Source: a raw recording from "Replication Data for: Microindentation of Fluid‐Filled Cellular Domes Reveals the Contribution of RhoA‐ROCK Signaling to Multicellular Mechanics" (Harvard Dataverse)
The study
The authors work with living cell monolayers that form fluid-filled domes, places where the sheet lifts off the dish. They indent domes with a micro-tensiometer to test the role of RhoA-ROCK signalling in multicellular mechanics. Cell type and species are not stated; a lab sheet suggests iPSC-derived choroid-plexus-like epithelium (inferred).

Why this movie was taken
It belongs to a permeability assay with 4 kDa dextran, in which nine fields were each recorded twice at '0hr' and twice at '2hr' of Rho activation, with no untreated time-matched control. This is field 5, second '0hr' run, begun 12 min after the first and taken as baseline; whether activator had just been added is not recorded. Top view, one confocal plane, 4x/0.2 NA, 3.04 µm/pixel, field 3.1 mm wide; 4 frames, 78 s apart, 0 to 234 s. Grey is 488 nm-excited fluorescence, inferred to be the dextran; darker means less dye in the optical section. There is no cell label, domes are not annotated, and bright specks are unidentified and clipped. Contrast is fixed within the movie but not comparable between movies. Dye and drug addition times are unknown; no stimulus is recorded during filming.

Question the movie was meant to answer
How is the dye signal distributed across this field at baseline, and does it change over about 4 min?

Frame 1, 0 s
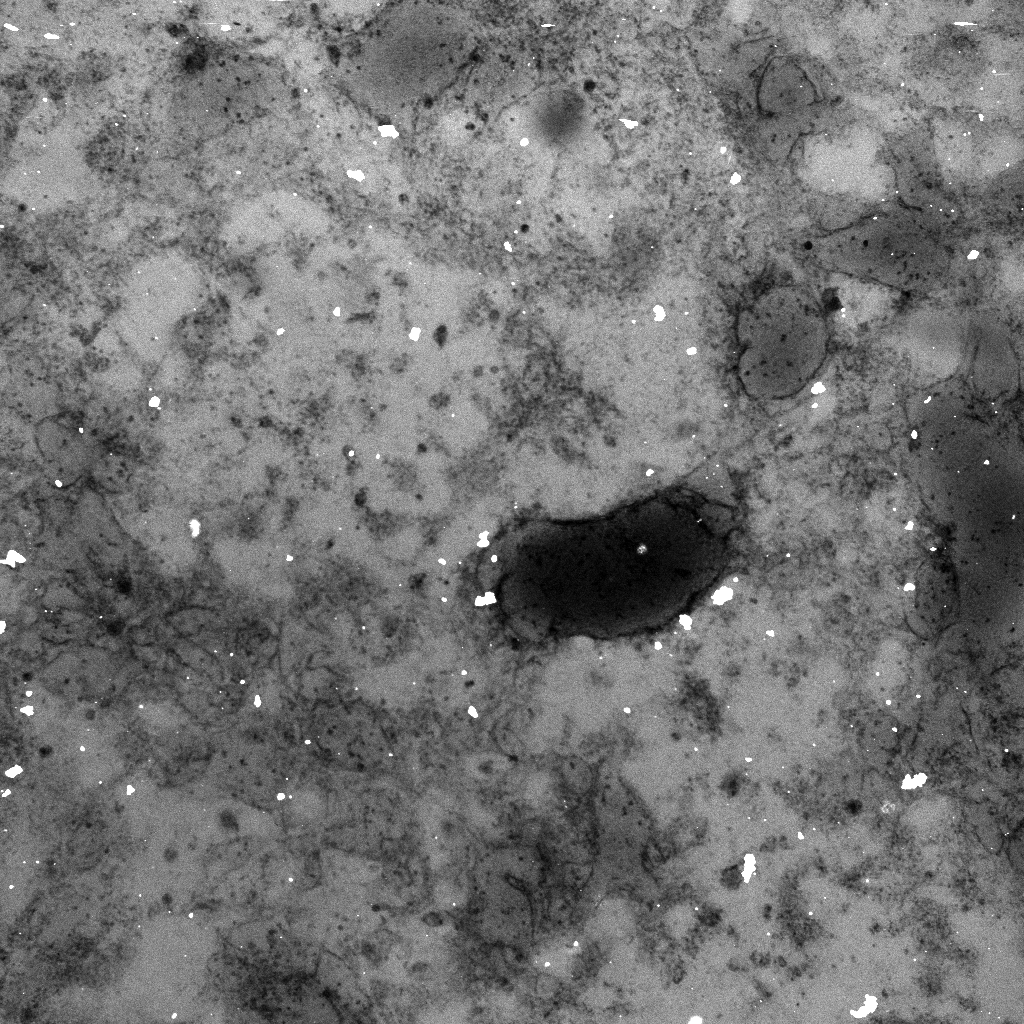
The system is a living epithelial sheet whose cells, in domed regions, have lifted off the dish over trapped fluid. In other dome-forming epithelia, directed transport pressurises the space under the sheet and actomyosin tension balances it (PMC10690596), while tight junctions hold the fluid in. RhoA-ROCK drives actomyosin contraction, which tensions the sheet and can loosen those junctions. The assay asks whether 4 kDa dextran, small enough to seep through leaky junctions, enters closed compartments as Rho is activated; this run serves as the baseline.

At this moment, the dye, inferred to be dextran, is unevenly shared between compartments. One elongated compartment near the centre, about 0.7 by 0.4 mm and so many cells across, shows only about an eighth of the signal around it. Its thin, folded rim is probably the cell layer seen edge-on, since intact cells exclude dextran. Just inside the rim the signal is higher, and it falls over about 0.1 mm to its lowest values in the middle, as expected if the sheet bulges highest there and displaces most dye from the thick optical section. A sealed dome is the likely reading, though a thick cell mass could also displace dye. A smaller rimmed compartment toward the upper right holds about two thirds of the signal around it, so it may be lower, leakier, open, or longer exposed to dye. Elsewhere, mottled dark patches and wavy strands probably mark cells and folds crossing the optical section, between paler dye pools. One frame shows this partitioning, but not whether dye is still moving.

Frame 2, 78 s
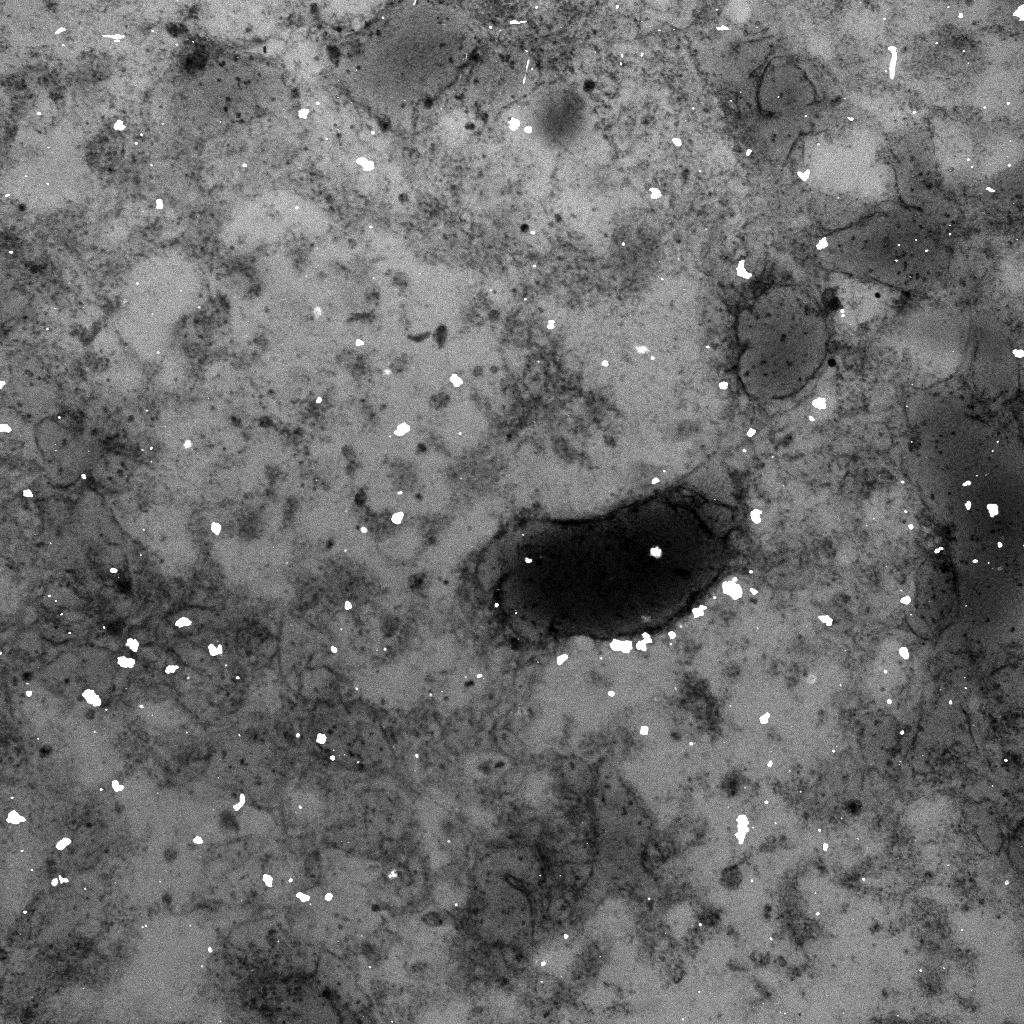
The epithelium holds its dye partition over these 78 s, with no filling of the central compartment. Signal falls by about 7% across the whole field, and the compartment's interior falls with it, from about 12% to 11% of its surroundings; a shared change like this probably reflects illumination or dye above the sheet rather than exchange across it. The folded rim stays in place. This fits a barrier: a 4 kDa dextran typically diffuses about 0.2 mm in water in this time (from a coefficient cited in PMC3821608), roughly the compartment's half-width, so an open gap should have begun to blur the boundary. Sealed cell junctions are the probable reason, although a solid cell mass would also stay dark. The paler upper-right compartment keeps two thirds of its surrounding signal, so any leak there is slow or already near balance.

The sheet shows no contraction, its rim holding to within about 1 µm. The fluid over it is moving, however. Unidentified bright particles rearrange and become more numerous, some now lining the compartment's lower edge, which suggests loose particles being carried or settling onto raised tissue. A round dark body, probably a floating cell or debris that excludes dye, appears to travel about 0.36 mm past the upper-right compartment. None of this says anything about junction leakiness.

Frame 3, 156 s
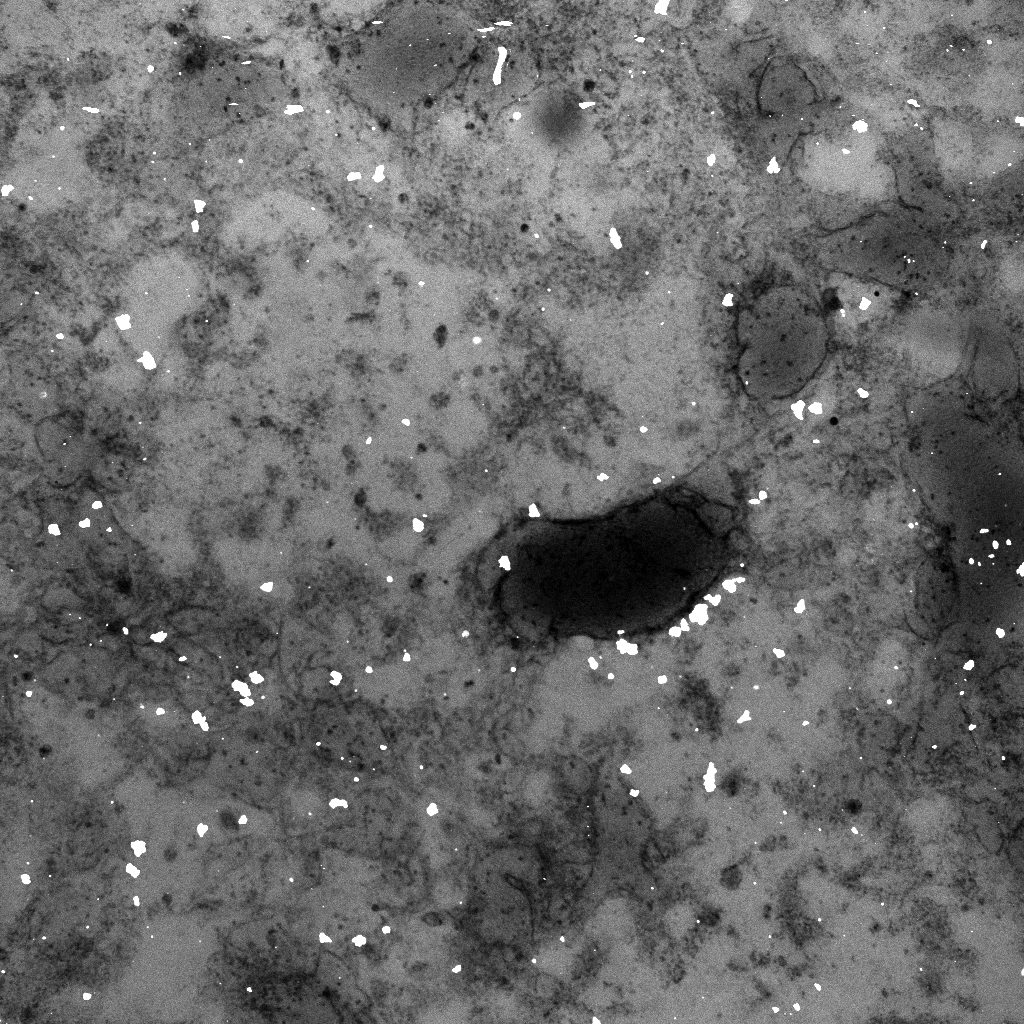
The epithelium keeps its dye compartments separate for a second interval. The central compartment stays at about 11% of its surroundings, and the smaller upper-right one stays intermediate, while the field as a whole fades only another 2%. Free 4 kDa dextran would typically spread about 0.3 mm in 156 s, beyond the compartment's half-width, so a wide opening is now harder to argue. Junctions tight enough to make entry very slow probably explain this, though a solid cell mass still fits. The folds and rims show no coordinated inward pull, so there is no sign of a contractile response.

Loose particles keep moving past the anchored tissue and their number is still rising across the field, including along the compartment's lower-right flank. Two that overlay its interior at 78 s are no longer there, yet the rim is unbroken. They probably passed above it within the thick optical section, so they are not evidence of a leak. The round dark body moves on by about 0.18 mm, half its previous step, which suggests that flow over the sheet is slowing there or that the body is settling.

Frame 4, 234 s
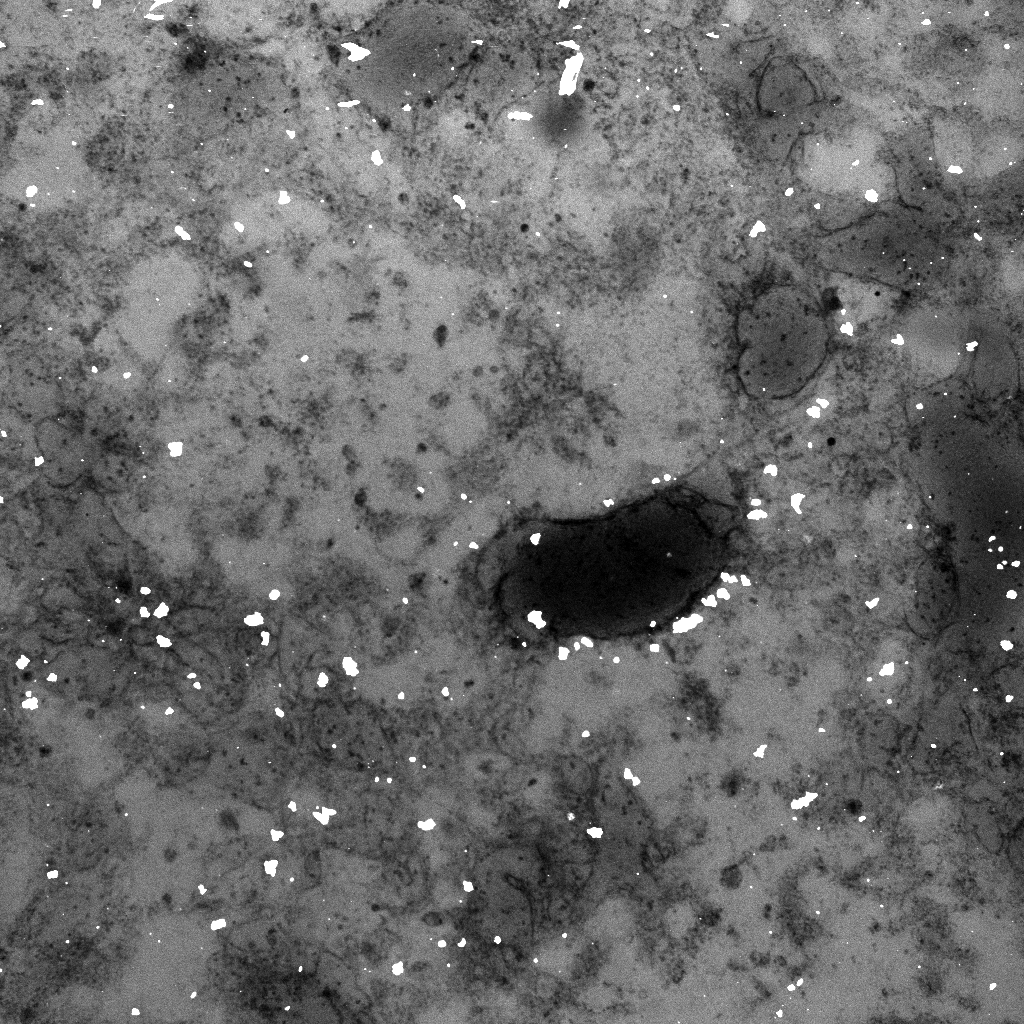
The epithelium ends this run with the dye partition it began with, so any exchange across the sheet is too slow to resolve over 234 s. The central compartment still shows about 11% of its surrounding signal, and the paler upper-right one about two thirds. The field as a whole no longer fades. Free 4 kDa dextran would typically have spread about 0.35 mm by now, roughly half the compartment's length, so an unobstructed opening is unlikely. Tight junctions around trapped fluid remain the probable reason, but slow leakage over hours is not excluded, and neither is a solid cell mass.

The cells' folds and rims hold position to within about 1 µm, so no contraction of the sheet is resolved.

Loose particles again overlie the compartment, mostly its paler end, while the rim stays unbroken, consistent with passage above it. Their number across the field has about doubled since the start, whereas the lower-right flank gained none in this interval. The small round dark body below the upper-right compartment has moved only about 60 µm, its shortest step so far, so it is probably coming to rest on the tissue or in slowing fluid.

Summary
Domes form where an epithelial sheet traps fluid beneath it. In other dome-forming epithelia, transport across the sheet pressurises the fluid and actomyosin tension balances it (PMC10690596); RhoA-ROCK signalling can also open tight junctions, and in infected kidney cells junction opening lets more 4 kDa dextran through (PMC6141481). Here the inferred 4 kDa dextran reports how well compartments exclude solute.

At 0 s the tissue already held an uneven dye distribution. A folded compartment, about 0.7 by 0.4 mm, excluded most dye, increasingly so toward its middle, while a smaller one toward the upper right was intermediate. At 78, 156 and 234 s both kept their shape and relative darkness. Free dextran would typically spread about 0.35 mm in 234 s, so an unobstructed opening is unlikely. Intact junctions around fluid probably explain the exclusion, but a solid cell mass would also stay dark.

The folds held position to within about 1 µm, so no contraction was resolved. The fluid was less quiet: loose bright particles about doubled across the field and gathered along the large compartment's lower-right flank up to 156 s, and a round dark body appeared to drift past in ever shorter steps. Drug timing is unknown, so the stillness of the tissue cannot be read as resistance to Rho activation.

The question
The movie answers this largely. The 0 s frame shows the distribution: widespread, mottled dye signal, one strongly excluding central compartment, intermediate compartments mainly toward the upper right, and a broad dark zone at the right margin. The signal does change: it falls about 7% by 78 s and 9% by 156 s, then holds. The fall is shared by compartments and surroundings, so the pattern does not change: the central compartment reads 12% of its surroundings at 0 s and 11% at 234 s, and the smaller one 67% and 66%. There is no filling. Two neighbouring fields in the same run also dim early, by 2 to 3%, so the cause is probably optical or in the overlying fluid, though the movie cannot say which.

Four frames from one plane cannot separate a sealed dome from a cell mass, or give permeability, because dye timing and compartment depth are unknown. Whether this is a true pre-activation baseline also remains open, and the movie cannot show a Rho effect.

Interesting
First, compartments exclude dye to different degrees. This could reflect unequal junction leakiness, but lower domes that only partly fill the thick optical section would also look intermediate, and the large compartment's own gradient from edge to middle shows how height could set the signal. The grading is clear; its cause is uncertain. Z-stacks with a membrane label, then timed dye addition and recovery after bleaching inside each compartment, would separate these.

Second, the large compartment's rim is folded, with doubled outlines at its left end and upper right, in all frames. The sheet may have excess area after partial deflation, or cells may be piled up. I am moderately sure of the folds and unsure of their history. Hours-long volumetric imaging with an actin label, with and without ROCK inhibition, would test this.

Third, particles multiply in the optical section during this run. Two neighbouring fields gain them too, whereas one of those fields, filmed 12 min earlier, kept a low, steady number. Something may have stirred or added to the fluid between runs, with particles now settling; that is a guess, but it matters for calling this a baseline. The lower-right flank already held more than its share at 0 s, so raised tissue probably intercepts them; cilia-driven flow is more speculative. A log of additions, faster particle tracking, cell-free dishes and cilia staining could distinguish handling, convection and cilia.

